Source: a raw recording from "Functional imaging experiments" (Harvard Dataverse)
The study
Two-photon imaging of one mushroom body output neuron type (MBON03, MBON04 or MBON22) in 27 tethered adult Drosophila, single- or group-housed, each in five 5-minute trials: alone, before, during, and 1 h and 2 h after a second fly enters. Some single-housed flies apparently never met one. The collection allows comparison of activity across social context and housing; each fly's alone trial is its control.

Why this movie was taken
It is epoch 3 of 5 for a female inferred to be single-housed; the second fly has just been let into the arena. She is head-fixed on an air-supported ball. MBON04 (beta'2mp-bilateral) neurites express GCaMP6s and tdTomato. Three panels show one field: top, GCaMP6s (green, calcium); middle, dF/F, black (0 or less) to pale yellow (2 or more), F0 being each pixel's 20th percentile; bottom, tdTomato (magenta, calcium-insensitive). Single plane, 0.311 µm/pixel, orientation unknown; 300 frames 1.00 s apart, 0 to 300.6 s, each averaging 8 raw frames. No timed stimulus; walking and encounters are not shown. Images are rigidly aligned and smoothed; drift, deformation and bleaching are uncorrected, so changes shared with tdTomato may not be calcium. The authors excluded the first minute because scan onset appeared to affect fluorescence.

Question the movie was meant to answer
Does calcium in MBON04 neurites change during this trial, where and when, and is any change independent of tdTomato?

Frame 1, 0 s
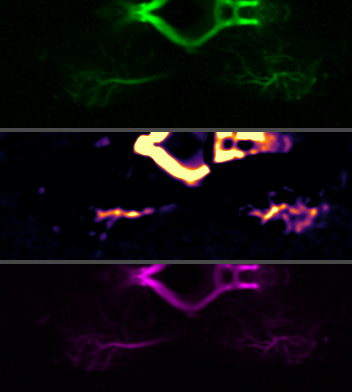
MBON04 is a mushroom body output neuron type. In published anatomy there is one cell per hemisphere, it is glutamatergic, and it has sparse dendrites in the β'2mp compartment, where Kenyon cells synapse, and dense axons to both hemispheres; 'bilateral' refers to the axons (PMC4273437). Dopamine neurons can change the strength of those Kenyon cell synapses, and a driver that includes this cell together with two related output neurons triggers avoidance when activated (PMC4273436). When these cells depolarise, calcium enters their neurites and GCaMP6s brightens within about a second, whereas tdTomato reports only how much neurite lies in the plane. The trial asks whether another fly's arrival alters this output.

Two fine arbors, one on each side, lie in the plane: one is a long trunk with wispy side branches, the other a dense spray of twigs. One plane cannot tell dendrite from axon. Both arbors are already well above their own low level, with dF/F near 1 to 2 along the trunk and main branches. That could be raised calcium, but tdTomato outlines the same branches and scan onset affects this first minute, so I would not call it a response. The thick, smooth bands above are very bright in both channels, so they are probably autofluorescent trachea or cuticle; their saturated dF/F more likely reflects movement or a fluorescence artefact than calcium. Their ring-like shapes at the field's edge are mirror copies left by image alignment, not vessel walls.

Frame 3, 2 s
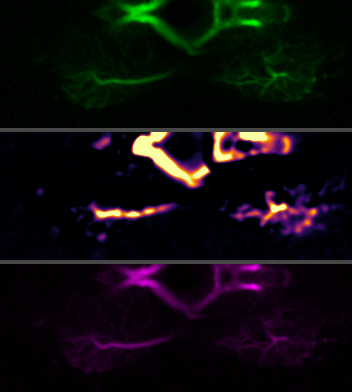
Between 1 and 2 s the brain moves relative to the imaging plane, so a slightly different slice of the MBON04 arbors is now sampled; from 0 to 1 s they had held steady. The long trunk gains a hooked outer end. The opposite arbor trades some twigs for a short branch rising from its main fork. tdTomato shows the same rearrangement, and the presumed tracheal or cuticular bands change profile in the same step. Neurites do not remodel this fast, and calcium entry would not reshape the bands or tdTomato.

The higher dF/F along the trunk and at the fork therefore mostly reports thicker neurite entering the plane: GCaMP6s and tdTomato strengthen together, and their ratio barely changes. The fly's own movement, such as leg, proboscis or head-muscle contraction, could have displaced the brain, as could settling of the focus at scan start; neither is shown. Nothing here yet indicates a response to the other fly.

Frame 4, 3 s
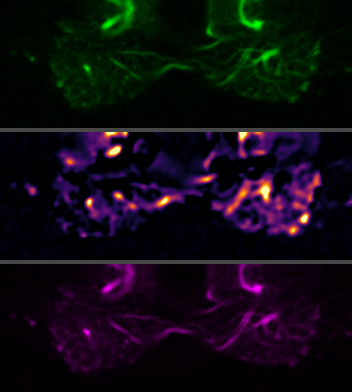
The brain shifts again between 2 and 3 s, further than before, carrying the imaging plane into a fuller section of MBON04. Both arbors are now cut across their width as dense, net-like fields of fine twigs, and thin neurites bridge the midline between them, as expected for a cell type whose dense axons reach both hemispheres; these fields are probably mostly axonal, since its dendrites are described as sparse (PMC4273437). The long trunk has gone, leaving short oblique segments and a cross-cut spot, while the other arbor shows thick parallel branches. tdTomato repeats each of these features, and the V-shaped band at the midline is replaced by separate curved profiles, so tissue has moved through depth, perhaps with some tilt.

The scattered dF/F peaks sit largely on thick branches and rim spots that tdTomato also shows. The stronger dF/F in the arbor with the thick branches therefore cannot be read as one-sided calcium entry. Comparing calcium with 2 s is not meaningful, because different neurites are being sampled.

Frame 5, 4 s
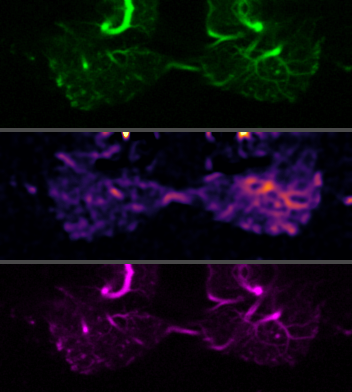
The brain moves again between 3 and 4 s, this time apparently toward the depth where it spends much of the trial. The isolated dF/F peaks collapse, and a lower, more even signal fills both MBON04 arbors and the midline bridge. The bright bands, tracheal or cuticular in my reading, fall mostly to baseline except at the field's edge, as expected if this slice better matches the one that set F0. tdTomato shows the same new anatomy, including a looped set of branches fanning from a thick root in one arbor, so the fall in peak dF/F is not evidence of calcium leaving the neurites.

What remains is more interesting: the twigs sit modestly above their low level, and the arbor with the looped branches is higher, near 1 around its root and lateral branches. That could be raised calcium, possibly stronger on one side, but residual depth mismatch, later bleaching or scan onset could also produce it. The next test is whether it falls while tdTomato and the anatomy hold steady.

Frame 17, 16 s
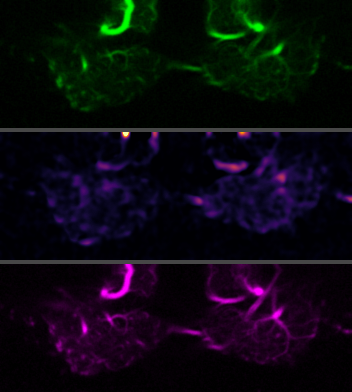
Between 4 and 14 s MBON04 passes the test set in the last note: GCaMP6s fades in both arbors while their branches and tdTomato look nearly unchanged. The fall is steepest by 6 s and then slow. The arbor with the looped branches drops from above 1 to about 0.5 around its root, and relative to tdTomato its twigs lose about a fifth of their GCaMP6s; the other arbor loses rather less, and the midline bridge weakens too. This part is not explained by a change of slice. It could be calcium subsiding on both sides, but the same fly's alone trial also opens with a fall over its first 15 to 20 s. A GCaMP-specific effect of scan onset is therefore at least as likely, and the fall is not evidence of a social response.

Between 14 and 16 s the brain shifts again. tdTomato shows a shortened bridge, a reshaped root and an extended oblique process, so the new dF/F spots there, and on the presumed tracheal band, mostly reflect the new slice.

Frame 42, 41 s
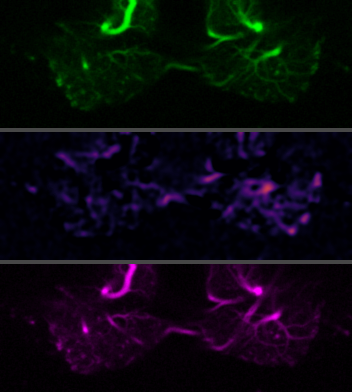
MBON04 has two probable calcium rises here, and each begins as the brain moves. Both arbors are dim by 20 to 26 s, extending the earlier decline. The brain shifts briefly at 27 s, and by 28 s, back in nearly the 24 s slice, a diffuse dF/F increase fills the twigs and main branches of the looped-branch arbor. GCaMP6s climbs about a fifth relative to tdTomato there and about a tenth in the opposite arbor, while the presumed tracheal bands keep their ratio. The rise lasts to about 35 s and is gone by 40 s. Bleaching cannot cause a rise, and a steadily decaying scan-onset effect would not reverse, so a burst of input to these cells is plausible. Its cause is unknown, because behaviour is not shown.

At 41 s the brain moves again: tdTomato shows an arched bridge and a new set of branches, which explains the sharp peaks at the root and outer twigs. GCaMP6s has nonetheless risen on both sides by some 15% relative to tdTomato within that second, so calcium is probably beginning to rise beneath the changed slice.

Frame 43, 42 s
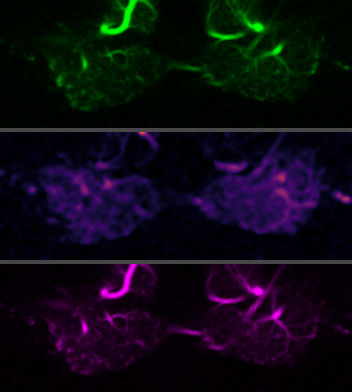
MBON04 calcium probably continues to rise in both arbors here, a second after the brain moved. The sparse dF/F peaks and dark gaps of 41 s give way to an even signal, roughly 0.2 to 0.4, that fills the fine twigs on both sides and stops at the arbor edges. Relative to tdTomato, GCaMP6s is now about a third above its 40 s level in the looped-branch arbor and about a quarter above in the other, so more neurite in the plane does not explain the fill. Shared input to the two cells could produce it, and so could either cell alone, since each sends axons to both sides in published anatomy. This rise is more two-sided than the one at 28 s; the midline bridge changes little.

Movement still explains the local peaks. tdTomato also shows the longer oblique process, the re-cut root with its curved branch, the altered bridge and the reshaped presumed tracheal arc, whose channel ratio stays flat. The rise began with a movement of the brain, which suggests a link with something the fly did, but behaviour is not shown and it cannot be tied to the other fly.

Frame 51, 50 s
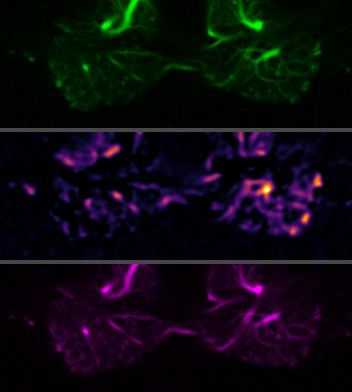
MBON04 calcium probably stays raised throughout, while the brain carries the arbors through the plane. At 43 s the fill is as strong as at 42 s in the looped-branch arbor and slightly weaker opposite. By 45 s both arbors show isolated dF/F peaks and dark gaps, and tdTomato shows an arched bridge, long oblique branches and a re-cut root, much like 41 s. The even fill is broken up by this change of slice rather than by calcium leaving: through 50 s GCaMP6s relative to tdTomato remains about 30 to 40% above its 40 s level in the looped-branch arbor and about 20% above opposite. A plateau of 8 s or more is much longer than GCaMP6s takes to release calcium after a single brief burst, so the cells are probably receiving maintained drive.

From 45 to 49 s the anatomy changes little. At 50 s the peaks sharpen and gaps deepen, including on the presumed tracheal bands, as the brain moves further in depth. Those local peaks are slice-driven, and the strong signal at the root and rim of the looped-branch arbor is not in itself evidence of one-sided entry. The brain probably alternates between preferred positions, perhaps with posture.

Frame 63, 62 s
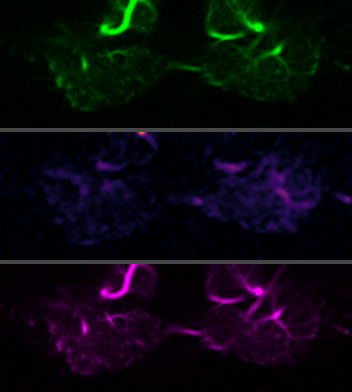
MBON04 calcium probably falls partway, while the brain settles gradually back toward its usual depth. From 50 to 56 s the peaks at the root and rim of the looped-branch arbor shrink and the gaps fill. tdTomato shows the long branches shortening, a small curled branch appearing in the opposite arbor and the bridge straightening, and the presumed tracheal bands lose dF/F too, so most of the fading of peaks is a return of the slice. GCaMP6s nevertheless drops by about a tenth relative to tdTomato in the looped-branch arbor between 53 and 56 s, and only slightly in the other. That fits drive easing rather than stopping, because both arbors remain above their 40 s level.

By 58 s both arbors are dim in dF/F. At 60 s a weak, diffuse increase fills the looped-branch arbor and persists at 62 s. The ratio to tdTomato rises there by 5 to 10% and not on the other side, so a small one-sided calcium rise is likely. A tracheal band also brightens in dF/F, which shows that the slice changed too, but its ratio does not change. The excluded first minute has ended, so scan onset should now matter less.

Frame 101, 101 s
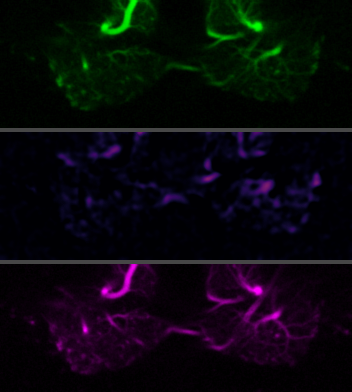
MBON04 probably has a calcium rise in both arbors from 69 s, the clearest candidate since the excluded first minute. At 68 s the brain shifts and GCaMP6s is near its low level; within two seconds it climbs by about a quarter relative to tdTomato in the looped-branch arbor, and by about half as much opposite. The signal holds to about 77 s, filling the twigs diffusely, with the main branches of the looped-branch arbor approaching a dF/F of 0.8. At 75 s tdTomato shows much the same root, branches and bridge as at 62 s, when dF/F was lower, and the presumed tracheal arc does not rise with the arbors, so depth is a poor explanation. The rise weakens by 81 s, partly returns from 86 to 90 s in nearly the same slice and is gone by 95 s, although tdTomato still outlines the arbors. Waxing and waning input reaching both sides, perhaps linked to the fly's own movement or state, could produce this; an encounter cannot be inferred.

At 101 s the brain shifts again. tdTomato shows a lengthened root and reshaped tracheal arc, so the patchy peaks there, like those at 68 s, mostly report the changed slice.

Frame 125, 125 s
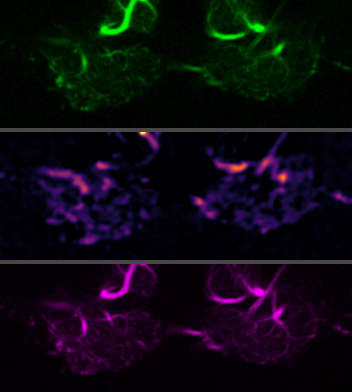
MBON04 probably has another strong calcium rise between 101 and 109 s. By 105 s GCaMP6s dF/F fills the twigs of both arbors, most strongly in the looped-branch arbor, and by 107 to 109 s that arbor's root and main branches approach 1. Relative to tdTomato, GCaMP6s gains about a third there and about a quarter opposite. tdTomato shows nearly the same root, branches and bridge throughout, and the presumed tracheal arc does not brighten with the arbors, so a depth change is a poor explanation for the rise. Shared synaptic input, stronger or better sampled on one side, would fit.

The signal has mostly fallen by 113 s in the looped-branch arbor and is near its low level at 117 to 121 s; the opposite arbor fades more slowly. tdTomato still outlines both arbors, so falling calcium is likely. This transient, lasting several seconds, resembles that at 70 to 77 s; its trigger is unknown.

By 125 s the brain has shifted again: tdTomato shows a shortened root, longer oblique process and interrupted bridge. The sharp dF/F peaks, including on the tracheal arc, mostly report this new slice. The net-like signal in the twigs between them does not: GCaMP6s has risen about a fifth relative to tdTomato in the looped-branch arbor and a tenth opposite within two seconds, so a brief calcium rise accompanies the movement.

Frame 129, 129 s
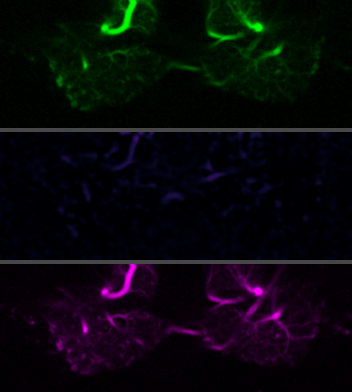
MBON04 calcium probably falls in both arbors between 125 and 127 s, before the brain moves. The diffuse dF/F in the fine twigs fades each second while tdTomato shows nearly the same root, branches and bridge. The presumed tracheal arc keeps most of its dF/F over those two seconds, so it serves as a useful control: depth change or bleaching should not dim the twigs so selectively. A fall over about 2 s on both sides would fit shared input stopping and GCaMP6s slowly releasing calcium.

From 127 to 129 s the brain returns toward its usual depth. tdTomato shows the root lengthening, the bridge becoming more continuous and the arc forking, so the last peaks vanish mainly because the slice changes. At 129 s both arbors are near their own low level although tdTomato still outlines them; that means low calcium, not necessarily silence.

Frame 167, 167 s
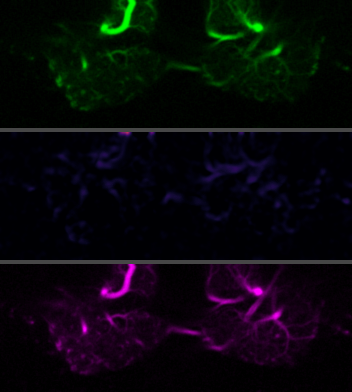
MBON04 stays at its lowest calcium of the trial so far from about 130 to 149 s, then probably rises in both arbors at 150 s. In the quiet stretch the brain swings through its whole range of positions, giving isolated peaks and dark gaps at 135 and 148 s that tdTomato re-cuts in the same way, yet GCaMP6s relative to tdTomato changes by only a few per cent. Displacement alone therefore does not mimic a calcium rise.

Between 149 and 151 s, just after the brain moves, GCaMP6s climbs by about a third relative to tdTomato in the looped-branch arbor and about a fifth opposite. By 154 s diffuse dF/F, roughly 0.1 to 0.3, fills fine twigs on the two sides more evenly than in earlier rises, while tdTomato shows nearly the same root, branches and bridge as at 142 s. Input common to the two cells would fit, as would drive to one cell with axons on both sides. The rise holds through the shift at 158 s, looks patchier at 161 s and is mostly gone by 167 s from similar anatomy, so bleaching cannot explain the sequence. The presumed tracheal arc brightens modestly at 154 s, but equally in tdTomato, which marks a small depth change and not calcium. What triggers the rise is unknown.

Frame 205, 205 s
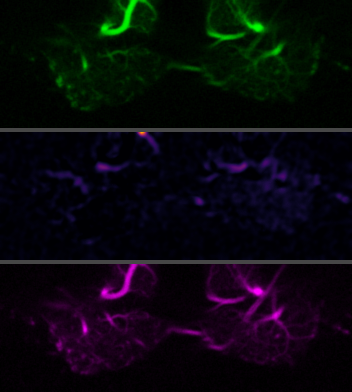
MBON04 probably has two more calcium rises, one starting at 170 s and one at 193 s, separated by a return to near baseline at 183 to 192 s. Each reaches its height within about 2 s of onset, with GCaMP6s up about 40% relative to tdTomato in the looped-branch arbor and about 25% opposite. The first then holds to 179 s; the second declines from 195 s and is weaker by 199 s. Diffuse dF/F fills the twigs on both sides but favours the looped-branch arbor, where the root and curved main branch reach roughly 0.5 to 0.8. tdTomato outlines those same branches at 186 s, when their dF/F is absent, and the presumed tracheal arc does not follow the rises. Calcium is therefore a better explanation than depth. The recurring pattern suggests episodic input with the same one-sided bias, or the same uneven sampling of the two cells.

At 180 s, and more weakly at 205 s, the brain shifts: tdTomato shows a shortened root and longer oblique process, so the peaks there and on the arc are mostly slice-driven. The twig net at 180 s also holds calcium that is still falling, and the faint twig haze left in the looped-branch arbor at 205 s is probably residual calcium. Nothing here times these episodes to an encounter.

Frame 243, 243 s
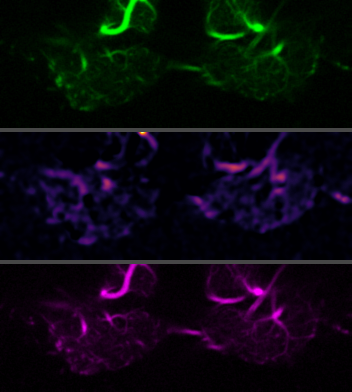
MBON04 probably has two more calcium rises, one from 223 to about 232 s and one from 236 s, after both arbors sit near their own low level at 211 to 222 s. In the first, diffuse GCaMP6s dF/F fills the looped-branch arbor most strongly by 224 to 228 s, its main branches reaching roughly 0.5 to 0.7. Weaker signal spreads through the opposite twigs and faintly along the midline bridge. Relative to tdTomato the gain is about 40% and 20%. The presumed tracheal arc and rim spots also brighten, but the arc does so equally in tdTomato, so a small depth change accompanies the rise without explaining it. Calcium is nearly back to its low level at 234 to 235 s.

The second rise is starting as the twigs glow weakly at 237 s, and peaks at 241 s, again favouring the looped-branch arbor, up about 30% there and nearly 20% opposite.

At 230 and 243 s almost the same dF/F peaks and dark gaps recur on the arc, oblique process, root and rim, while tdTomato shows a shortened root and longer oblique process. Those peaks come from a brain alternating between preferred positions. The net-like twig signal beneath them is raised calcium on the way down from each rise.

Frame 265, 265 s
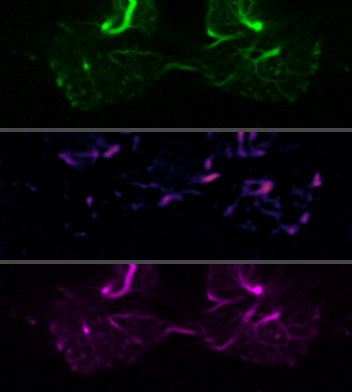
MBON04 calcium probably falls after 243 s and then stays mostly low, apart from one small rise near 256 s, while the brain keeps moving. At 247 to 250 s both arbors approach their own low level at about the usual depth, although tdTomato still outlines their branches. At 254 and 261 s the brain returns to nearly the 243 s slice: the same peaks recur on the presumed tracheal arc, root and midline edge, but the net-like twig signal of the looped-branch arbor is almost gone. This near-matched comparison supports raised calcium in those twigs at 243 s. The opposite arbor keeps weak patches at 254 s, as calcium there starts up slightly.

At 256 to 258 s, and further at 265 s, the brain shifts to another slice. tdTomato shows an arched bridge, long branches, a lengthened root and a forked arc, and dF/F peaks follow these structures with dark gaps between. Around 256 s GCaMP6s also gains 10 to 15% relative to tdTomato on both sides for about 3 s, a small calcium rise that again comes with movement. At 265 s it does not, so those peaks are slice-driven. The shifts may reflect the fly's movement, which is not shown.

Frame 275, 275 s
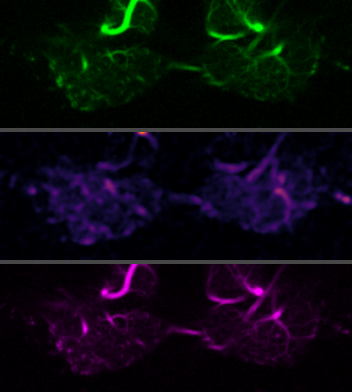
MBON04 calcium probably rises again from 270 to 271 s, starting together in both arbors and strongest in the looped-branch one. The last slice-driven peaks fade by 270 s as the brain returns toward its usual depth, leaving both arbors near their own low level. By 272 s diffuse GCaMP6s dF/F fills the looped-branch arbor's twigs and main branches, the latter reaching roughly 0.6, and this persists at 273 s. Relative to tdTomato, GCaMP6s is up about 30% there and nearly 20% opposite. tdTomato shows a slightly altered slice but no comparable brightening, and the presumed tracheal arc stays weak, so synaptic drive with the usual bias fits better than depth.

By 275 s the brain shifts again: tdTomato shows a shortened root and longer oblique process, which explains dF/F along that process and the arc. The twigs now glow on both sides almost equally. In the looped-branch arbor the ratio to tdTomato has levelled off, while the opposite arbor continues to gain, so the late evening-out is probably real calcium and not only the new slice.

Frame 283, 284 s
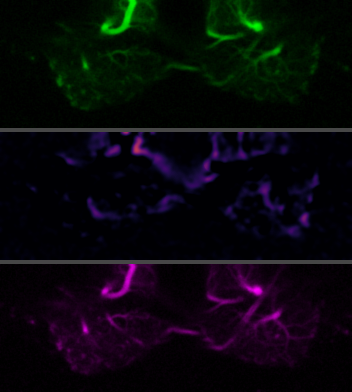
MBON04 calcium probably falls in both arbors between 276 and 278 s and stays low afterwards. At 276 s the GCaMP6s dF/F still fills the twigs on both sides, slightly weaker than at 275 s; by 278 s only a faint trace follows the branches, while tdTomato still outlines root, twigs and bridge. The slice shifts slightly in that step, so depth may contribute to the drop. However, at 280 and 283 s the brain returns close to the earlier slice and the presumed tracheal arc is as bright in dF/F as at 276 s or brighter, yet the twigs stay mostly dark. This supports raised calcium on both sides at 275 s and its decline within seconds, as expected if shared input stopped.

At 284 s the brain shifts again. tdTomato shows longer branches, an extended bridge and a forked arc. The dF/F along these structures, and in a diffuse midline band that is probably out-of-plane tissue, mostly reports displacement rather than new calcium entry.

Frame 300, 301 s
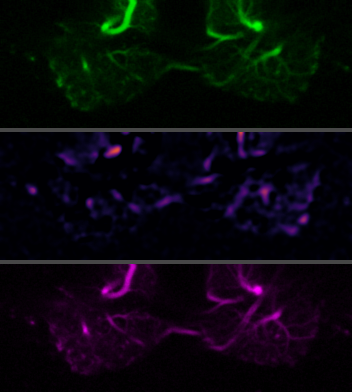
MBON04 probably has another calcium rise between 284 and 287 s, again strongest in the looped-branch arbor, and a further one just starting as the trial ends. In the first, diffuse GCaMP6s dF/F fills that arbor's twigs to about 0.2 to 0.4 and its main branches to about 0.7, with a weaker net on the other side that is near its height by 285 s. tdTomato shows no matching brightening and the presumed tracheal arc stays weak, so synaptic drive fits best, although the slice also changes. By 290 s the looped-branch twigs are dark. The brain has shifted, but the same slice at 292 and 298 s is also dark there, and that arbor is near its low level at 295 s, so calcium has probably fallen; the other arbor is slower to clear.

The recurring peaks on the arc and oblique process at 290, 292 and 298 s are slice-driven, as are most of those on the root and bridge at 301 s. In the last two seconds, however, GCaMP6s gains about 30% relative to tdTomato in the looped-branch arbor and about 10% opposite, so the faint twig signal at 301 s is probably calcium beginning to rise as the brain moves.

Across the trial, MBON04 probably shows repeated tdTomato-independent rises lasting seconds, usually with the same one-sided bias and often starting as the brain moves. Linking them to the other fly would need behaviour.

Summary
MBON04 is a glutamatergic output neuron that, in published anatomy, has sparse dendrites in β'2mp and dense axons to both hemispheres (PMC4273437), so the two net-like arbors are probably mostly axonal. Depolarisation admits calcium, which brightens GCaMP6s, while tdTomato reports how much neurite is in the plane. The brain moved through several depths from 0 to 4 s. Both arbors then dimmed to about 26 s, but the same fly's other trials open with a similar fall, so scan onset is a likely cause. Probable calcium rises followed at 28 to 36 s and from 41 s, the latter held past 50 s across a large change of slice. After the first minute, rises began near 69, 86, 101, 124, 149, 170, 193, 223, 236, 270 and 284 s, with a small one near 256 s and another starting at 300 s. Most lasted 5 to 15 s, with GCaMP6s up about 30 to 40% relative to tdTomato in the looped-branch arbor and about 20 to 25% opposite. Between them it fell to a low level, lowest at 130 to 149 s. Brain shifts produced sharp dF/F peaks, re-cut in tdTomato, that were mostly not calcium. Low dF/F does not prove silence.

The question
Yes for change, place and independence; no for social cause. Calcium probably changes repeatedly in twigs and main branches of both arbors, most strongly in the curved main branch and distal processes of the looped-branch arbor, and only about 10% in the midline bridge. Two controls support independence from tdTomato. From 130 to 149 s the brain swept its range of positions while the arbors' ratio of GCaMP6s to tdTomato varied by only a few per cent. The thick bands, probably trachea or cuticle, keep an almost constant ratio throughout. The 41 to 53 s and 149 to 164 s rises persist through changes of slice. The alone trial shows rises of similar size, covering a similar share of time (about 45%, against 43% here, after the first minute), so nothing here points to a social effect. One fly cannot exclude one.

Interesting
1. Both arbors rise together, within about a second, but unequally. Shared input could drive both cells, or one cell could fill axons on both sides. The co-variation is strong (correlation 0.89); true asymmetry is uncertain, because the plane may sample the sides unevenly. Volumetric imaging with one cell labelled would test this.

2. Rises tend to start as the brain moves. Frame-to-frame change in tdTomato at onsets exceeds chance in this trial, alone and before the fly entered, but not clearly at 1 and 2 h; falls show no such link, which argues against a pure motion artefact. MBON04 belongs to a glutamatergic group whose activation suppresses sleep (PMC4273436), and glutamatergic neurons as a class become more active during walking (PMC10168698). Movement or arousal driving these cells is therefore plausible, but behaviour is not shown. Filming legs and proboscis would test it.

3. Onsets are some 13 to 32 s apart, which could mean a slow fluctuation in arousal or dopamine-modulated input. Confidence is low, because intervals vary. The rises persist when she is alone, so another fly is not required. Imaging dopamine neurons at the same time could test the source.

